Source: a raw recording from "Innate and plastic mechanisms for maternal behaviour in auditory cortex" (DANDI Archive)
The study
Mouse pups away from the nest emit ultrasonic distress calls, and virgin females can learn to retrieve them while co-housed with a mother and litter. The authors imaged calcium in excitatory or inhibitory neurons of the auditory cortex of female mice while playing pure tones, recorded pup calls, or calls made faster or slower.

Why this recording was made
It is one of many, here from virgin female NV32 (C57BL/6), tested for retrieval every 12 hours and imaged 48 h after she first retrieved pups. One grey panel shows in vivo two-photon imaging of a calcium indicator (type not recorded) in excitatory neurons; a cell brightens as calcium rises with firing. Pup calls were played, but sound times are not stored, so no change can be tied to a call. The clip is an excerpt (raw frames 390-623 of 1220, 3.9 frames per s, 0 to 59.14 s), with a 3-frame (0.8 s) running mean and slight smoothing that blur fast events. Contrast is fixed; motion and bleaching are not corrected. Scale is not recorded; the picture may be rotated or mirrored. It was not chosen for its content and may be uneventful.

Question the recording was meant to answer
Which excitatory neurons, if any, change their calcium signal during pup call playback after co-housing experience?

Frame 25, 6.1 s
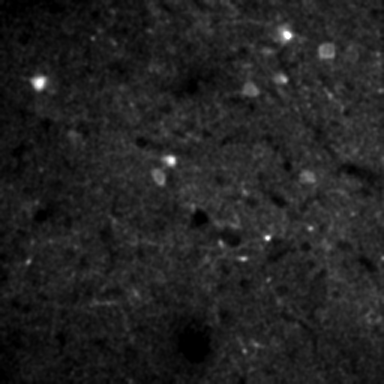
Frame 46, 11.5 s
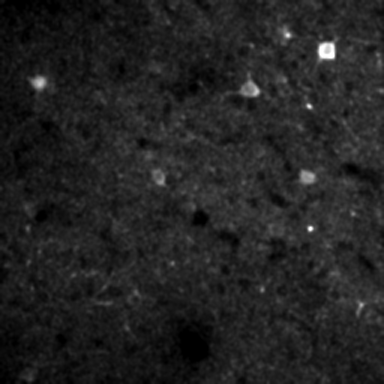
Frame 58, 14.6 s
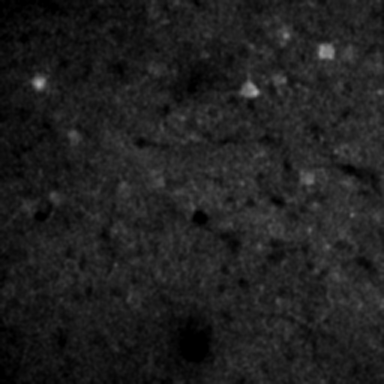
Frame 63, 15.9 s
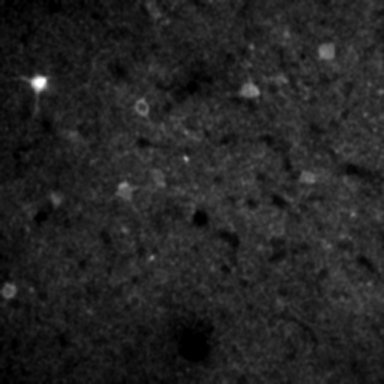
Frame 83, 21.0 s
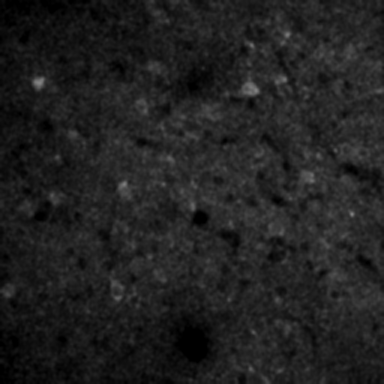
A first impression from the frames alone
The hub of the 30 s arbor also lit at about 6 s, apparently without its branches. Seen: at 29.5-30.7 s fine branches converge on a hazy patch with a bright spot at the hub. A bright spot in what looks like the same place, relative to the round gap and elongated gap, was already lit at 6.1-6.7 s, with no radial branches visible. The notes treat these as separate events. Known: a dendrite crossing the plane looks like a spot, and calcium can be confined to a trunk or spread into its branches. Inference: the hub may be an ascending trunk or branch point of an out-of-plane neuron that had one restricted event and one that invaded the branches. Rivals: a weaker first event whose branches fell below noise, two different neurites overlapping, or a non-neuronal branched cell such as an astrocyte if labelling leaked.

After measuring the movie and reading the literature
Same bright spot, different branches lit each time
One bright point among nerve fibres in mouse auditory cortex flared about equally strongly twice, with one thin branch lit both times but a second branch and a wider spray of fibres only the second time; whether these fibres belong to one cell or two overlapping cells cannot be told from this recording.

First, the tests that would decide ownership, a z-stack and the full unclipped recording, could not be run, and one test went against my favoured reading.

A bright point among nerve fibres in auditory cortex flared at about 6 s and about 30 s. It is one place: the fitted centres agree within about half a pixel. In frames where the display is not clipped the two flares are matched (2169 and 2160).

What surrounded it differed, though not as first described. The hub was not alone at 6 s. The inner part of a lower-left branch and a V-shaped neurite lit in both events in proportion to the hub (0.093 vs 0.081; 0.234 vs 0.238). A downward branch, a haze and three spots to the right lit clearly at 30 s only; scaled to the hub, the downward branch should have gained about 310 units at 6 s and gained 22, with a noise spread of 40. A weak first event is therefore unlikely. This is one clear event of each kind at one hub. A small flare at about 10 s lacked the downward branch; one at about 38 s may have had it, but that depends on the baseline.

My leading explanation, at about 50%, is that fibres of two excitatory neurons overlap here and both fired at 30 s, when much of the field was active (25 of 89 distant spots). Subtracting the first event leaves the downward branch as its own line. Against this, the second group's one strong event fell wholly within hub activity (p 0.042), few distant spots behave so (2 of 89), and few distant spots lit in both events (3 of 15 of those lit at 6 s). Nor are the groups tidy: the lower-left branch faded before the hub at 30 s but not at 6 s, and outside the big events correlations do not separate them. One neuron with a partial and then a complete event remains at about 38%. The branches were not followed in depth and no soma was assigned, so the cause is untested.

None of four other movies showed a clear repeat, but that search was crude. Running means, smoothing and contrast act on both events alike and could not erase one branch selectively; a single optical plane, however, can merge separate fibres.

The paper could not be opened, and the record is silent on neurites. The nearest paper opened found branch-specific events in layer 5 tufts rare and small, which counts against a full-size restricted event. Branch differences themselves are known. Nothing new is established.

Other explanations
1. One neuron, one event restricted to part of its arbor and one filling it: about 38%. For: nesting and geometry above. Against: the restricted event is as large as the global one, whereas in layer 5 tufts branch-specific events averaged 3% and were the smallest; no soma or z-continuity seen.
2. Weaker first event with branches below noise: disfavoured for B, expected +310, measured +22, null 40, in unclipped hub-matched frames.
3. Motion or focus bringing branches into plane: about 5%. In-plane shifts under 1 px at both events, and the inner lower-left branch and V are equally visible both times; z-drift was not measured.
4. Astrocyte or other labelled glia: about 3%. Events rise and fall in seconds on thin straight processes.
5. B as dendrites of the bright soma at (308,177): a version of the two-cell reading. Its stub rises just before B, but when that soma fires again, more weakly, at fr 183-200 B stays flat.
6. The ring soma at (276,229) beside the hub: its rim rises +177 in E2 and not in E1 (-73); could be haze.

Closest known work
Nearest: PMC6974354 (passages read; Francioni 2019). Same: sibling branches compared by event size in vivo; branch-specific events averaged 3% and were the smallest. Differs: known single layer 5 neurons, apical tuft, visual cortex.
PMC6821494 (passages read; Kerlin 2019): most dendritic transients coincide with global events, local signals compartmentalised by branching. Differs: soma and dendrites of one cell imaged together, motor cortex.
PMC8979587 (passages read; Landau 2022): back-propagating spikes give calcium in some L2/3 branches and not in sister branches. Differs: a fixed branch property in patched cells, not an event-to-event change.
PMC6664352 (passages read; review): apparent branch-specific signals may be global events that did not invade every branch.
PMC5823956 (abstract only): out-of-focus light from other cells contaminates ROIs, as in the favoured reading.
PMC9233502 (abstract only): dendrite imaging in mouse auditory cortex, another question.
PMC4476301 (Cichon and Gan, cited): not openable.
Left as new: nothing established; only an unresolved single example with a large restricted event.

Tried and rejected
Weak-first-event reading: disfavoured by matched, unclipped frames. Position mismatch: not found. 'No branches at 6 s': wrong, lower-left branch and V lit. Long lower-left path: its outer part is contaminated by a separate neurite in E1, so the inner segment was used. My earlier claim that the 38 s event repeats the 30 s pattern is narrowed: the downward branch is baseline-dependent. My earlier argument that a far line lit in both events is weakened: only 3 of 15 far spots repeated. My earlier kinetic argument is withdrawn: the downward branch peaks at fr 118-119 and is 0.31 at fr 121 (hub 0.96), but the lower-left branch and V also fall before the hub.
PROCESSING: the 3-frame mean, smoothing and fixed contrast apply equally to both events and cannot remove one branch while keeping another. They blur onsets, so order of activation is not readable. Clipping was avoided in a check. A single optical plane does merge fibres at nearby depths, and this alone could make two cells look like one hub. The clip is 234 of 1220 raw frames, so the event count is small.

